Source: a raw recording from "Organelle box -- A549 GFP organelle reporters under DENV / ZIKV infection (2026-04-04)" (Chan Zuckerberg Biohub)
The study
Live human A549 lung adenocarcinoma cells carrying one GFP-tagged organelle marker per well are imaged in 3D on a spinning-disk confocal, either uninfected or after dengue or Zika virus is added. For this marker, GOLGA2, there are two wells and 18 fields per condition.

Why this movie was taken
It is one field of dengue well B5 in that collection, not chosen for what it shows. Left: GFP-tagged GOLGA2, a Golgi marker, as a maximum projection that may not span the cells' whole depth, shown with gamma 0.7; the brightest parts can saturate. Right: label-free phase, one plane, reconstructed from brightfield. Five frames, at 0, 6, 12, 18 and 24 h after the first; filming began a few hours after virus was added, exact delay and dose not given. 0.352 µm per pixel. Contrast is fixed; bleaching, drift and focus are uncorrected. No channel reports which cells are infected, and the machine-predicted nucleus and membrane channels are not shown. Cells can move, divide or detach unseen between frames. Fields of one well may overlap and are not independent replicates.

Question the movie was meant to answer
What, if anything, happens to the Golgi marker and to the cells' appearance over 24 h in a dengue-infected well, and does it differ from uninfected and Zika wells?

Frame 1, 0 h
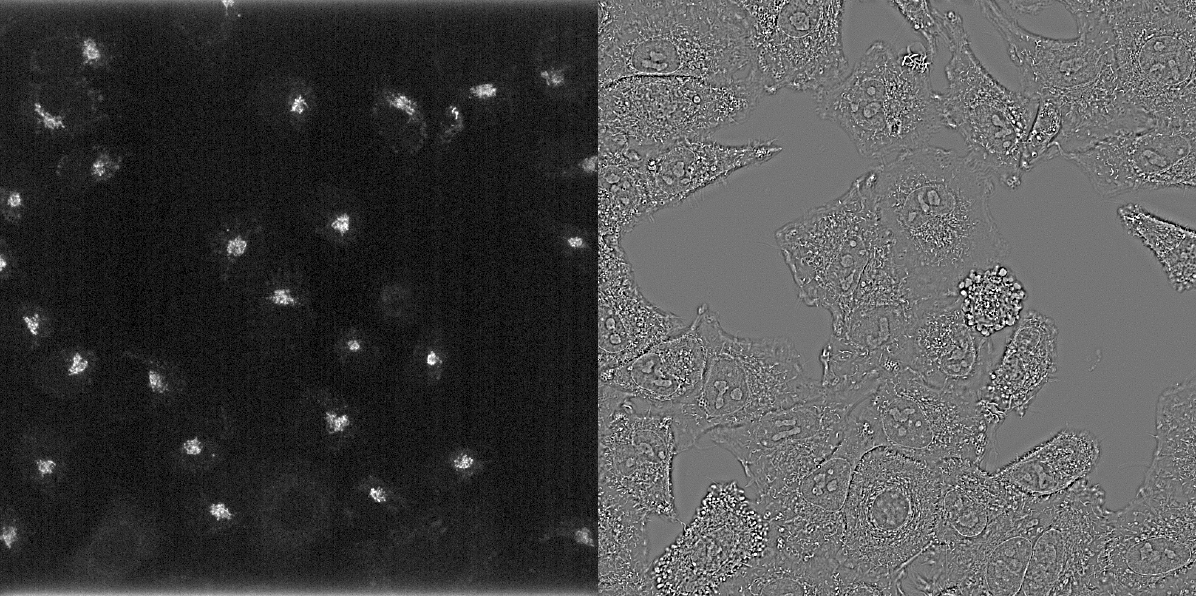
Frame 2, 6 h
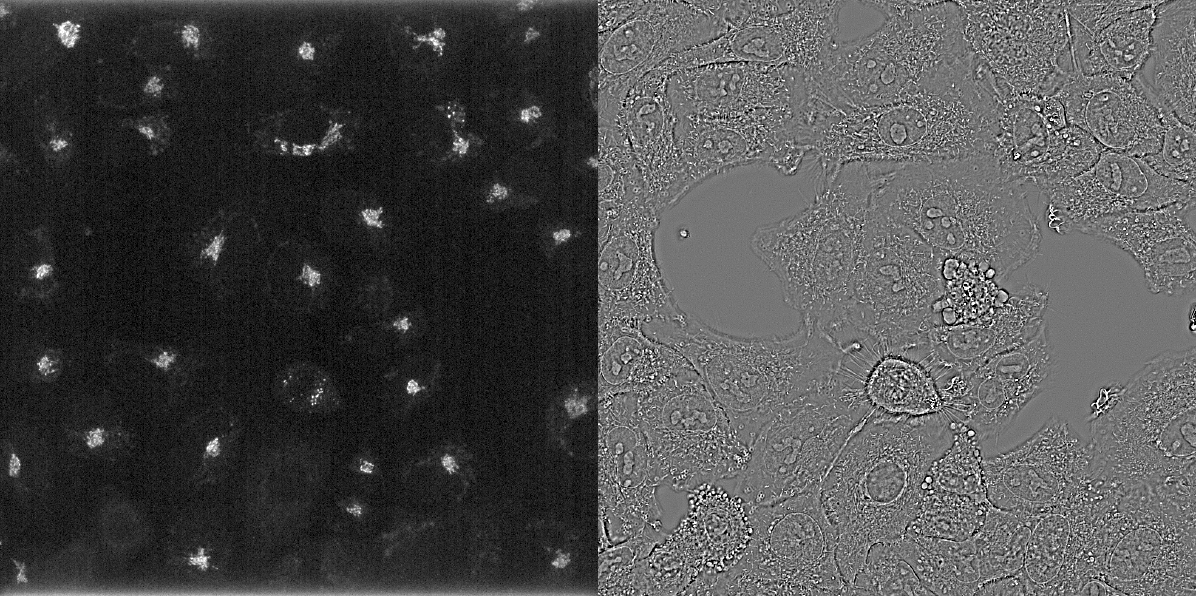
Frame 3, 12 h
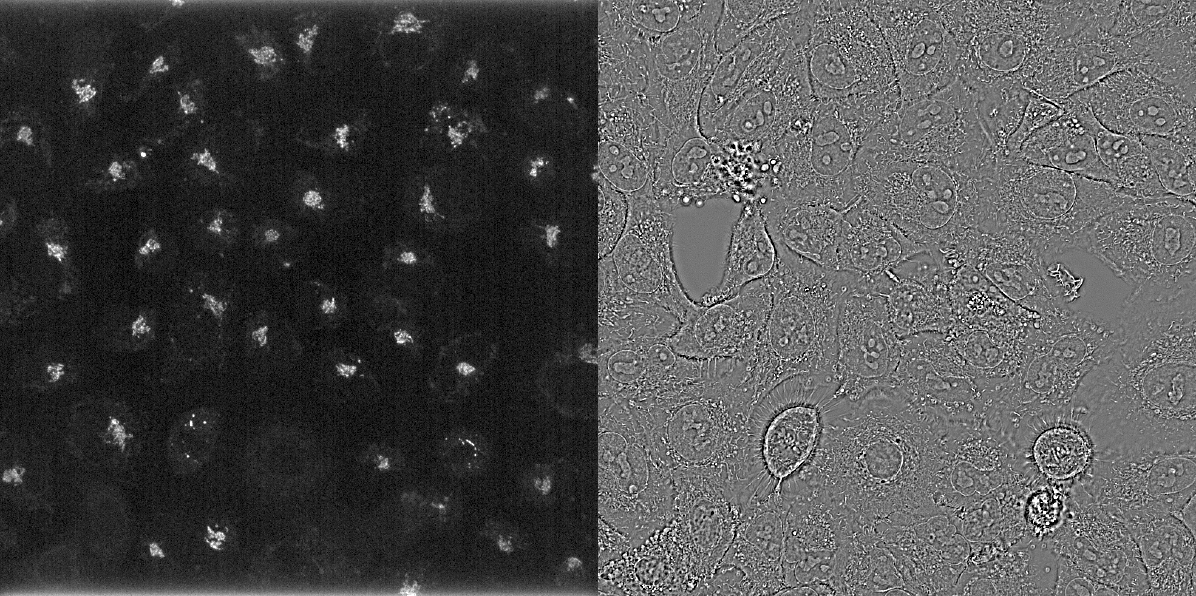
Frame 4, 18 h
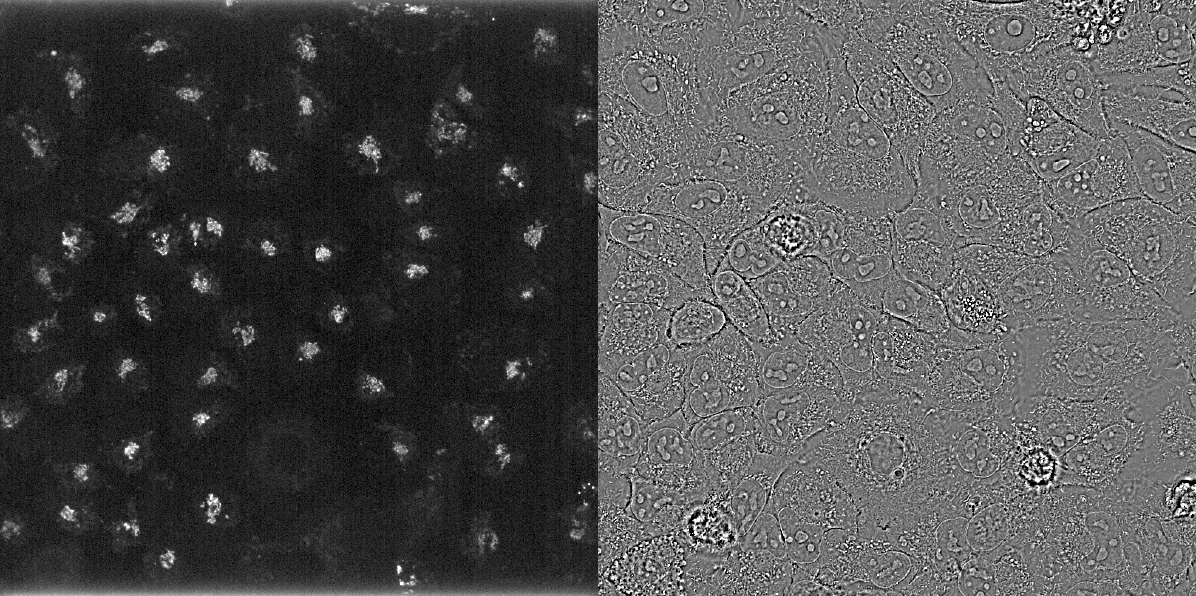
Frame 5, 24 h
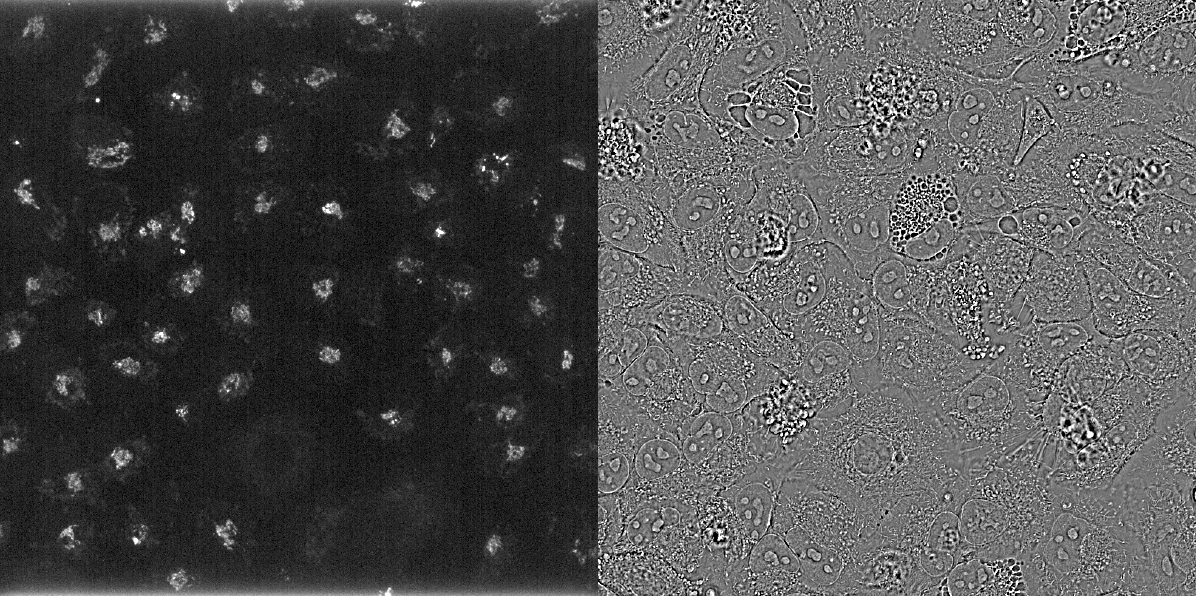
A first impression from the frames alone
Two distinct late cytoplasmic states with opposite Golgi outcomes: large clear vacuoles with GOLGA2 in bright round puncta, and fine foam with a compact Golgi. Seen: at 24 h one cell has several large, clear, tightly packed vacuoles around its nucleus, and its GOLGA2 is mostly a few intense round puncta with faint fragments. A nearby cell is filled with many small, fairly uniform dark-rimmed vesicles, has a smooth crescent-shaped area along one side, and has a compact GOLGA2 cluster at its location. Neither state is evident there at 18 h. Inference: these could be different compartments (swollen ER or endolysosomes versus lipid droplets or small endosomes), or early and late stages of one process. If they are separate, Golgi breakup may follow the large-vacuole route (paraptosis-like) and not the foamy route. The compact Golgi could instead belong to an overlapping neighbour.

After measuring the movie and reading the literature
Dengue-well cells vacuolate late; Golgi split unproven
By the last frame about a dozen cells in three dengue fields had filled with clear-looking bubbles of varying sizes, but in the eight whose Golgi could be measured, bubble size did not reliably predict whether the Golgi had gathered into bright spots.

What is missing comes first: no channel marks infection or identifies the vacuole compartment, and no cell was filmed passing from one state to the other. Cause, compartment and any vacuole-Golgi link are therefore untested.

The two cells are real. At 24 h one has large clear vacuoles around its nucleus (median 5.0 µm) and another has smaller ones (median 2.95 µm) plus one of about 5 µm; neither is present there at 18 h. The foamy cell's smooth crescent is its nucleus, and its compact Golgi lies beside it within the foam; a projection cannot wholly exclude a neighbour.

Vacuolation goes with virus wells in the movies opened. By eye I counted 12 vacuolated cells in three dengue fields over two wells, 3 in one Zika field and none in two uninfected fields. A dark-lumen detector reached 140, 107 and 97 in dengue, 50 in Zika, and 20 and 5 in uninfected fields, although it also marks debris.

The two-state reading is weak. Three of eight measurable dengue cells mix fine foam with larger vacuoles, and five chosen cells span medians of 2.6-6.3 µm. That favours one variable process but cannot prove a continuum.

The Golgi contrast is narrower than stated. In the large-vacuole cell GOLGA2 has gathered into a few bright puncta. Its bright cluster is as compact as at 18 h (2.60 v 2.61 µm); counting fainter signal it is a little looser (3.81 v 3.28 µm; 13% v 8% outside the main piece), far below a visibly dispersed Golgi (25-53%). Bright puncta occur in three of four larger-vacuole cells and one of four foamy cells (Fisher p=0.49; rank p=0.20-0.34), which neither establishes nor excludes a difference. None of three Zika-well vacuolated cells has them. Puncta also occur in dengue-well cells without vacuoles, though the B2 field had few bright-punctate clusters at 24 h.

Best explanation: late flavivirus vacuolation of variable size, possibly swollen ER by analogy with Zika. The nearest paper opened reports expanded, diffuse GM130 in dengue and Zika infection. The record has no paper. What remains new is a weak, post hoc hint from eight cells, which blind scoring with ER, LAMP1 and infection markers could test.

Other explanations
1. Two routes with different Golgi outcomes (about 0.15). For: 3/4 v 1/4, direction stable over settings. Against: p=0.20-0.49, exceptions in both classes, mixed cells, 0 of 3 Zika-well cells with bright puncta. With 4 v 4 cells it is not excluded.
2. Foam is lipid droplets (about 0.1). For: small, fairly uniform. Against: dark lumens in bright walls, unlike dense nucleoli; but filtered single-plane phase can ring, and large lumens are only mid-grey, so content is not measured.
3. Endolysosomal or macropinocytic vacuoles, including after debris uptake (about 0.25 for the compartment). For: refractile debris lies on or beside 2 of 3 vacuolated cells in the B2 field. Against: neither index cell carries obvious debris. No marker tests it.
4. Compact Golgi belongs to a neighbour (about 0.1). Against: it lies in the foam beside that nucleus; the projection cannot exclude overlap.
5. Focus or reconstruction artefact (<0.05): normal cells lie alongside in the same plane, and it repeats in two wells.
6. Crowding or culture age (about 0.1): dengue fields are denser at 24 h (61, 62, 45 v 50, 47 clusters), but the B2 field has uninfected-like density and still 3 vacuolated cells.

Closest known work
Nearest opened: PMC8648732 (passages). GM130 (= GOLGA2) in dengue- and Zika-infected BHK-21, Vero E6 and mosquito cells becomes expanded/fuzzy, read as Golgi stress. Same protein and viruses; fixed cells, diffuse rather than punctate pattern; passages read did not link it to vacuoles.
PMC7508361 (opened): Zika in human myoblasts gives strong vacuolation and paraptosis-like change by EM; other cell and virus, no Golgi comparison in passages read.
PMC6971992 (review, opened): summarises Monel et al. 2017, ER-derived vacuoles and paraptosis-like death in Zika infection. That paper (PMC5470047) could not be opened.
PMC9640912 (opened): live ER reporter for dengue; no hits for vacuoles or A549.
PMC8699624 (opened): Zika viroplasm, centrosome and Golgi MTOC; only Golgi passages read.
Not opened, abstracts only: PMC9555206 and PMC7697661, Zika vacuoles in neural progenitors; PMC8121593, dengue exposure vacuolates blood monocytic phagocytes; PMC8435300, Golgi barely visible by EM in Zika-infected glioblastoma.
Left as new: only the unproven pairing of vacuole size with Golgi state in single live cells.

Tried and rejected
Automatic compartment sizing failed on large vacuoles (2 compartments of about 1.5 µm in the plainly large-vacuole cell). Radial profiles replaced it, but 30 of 47 hand-placed seeds gave values and some are doubtful (9.0, 1.4 µm), so medians are rough. Peak/median is noisy and threshold-dependent (index cell 5.2-15.5); edge glow and two-cell windows make false hits. Bright-punctate counts at 24 h: 11/61, 16/62, 3/45 dengue; 1/50, 2/47 uninfected; 5/39 Zika; not a calibrated rate. The 'dispersed' control may include more than one cell. GFP is a projection that may miss depth, with gamma and saturation; it could stack overlapping Golgi or hide faint pieces, but could not make the phase vacuoles. Phase is one filtered plane, so apparent vacuole size depends on the cut and content is unresolved. The foamy cell's nucleus at 18 h is uncertain. Other marker wells were not available.

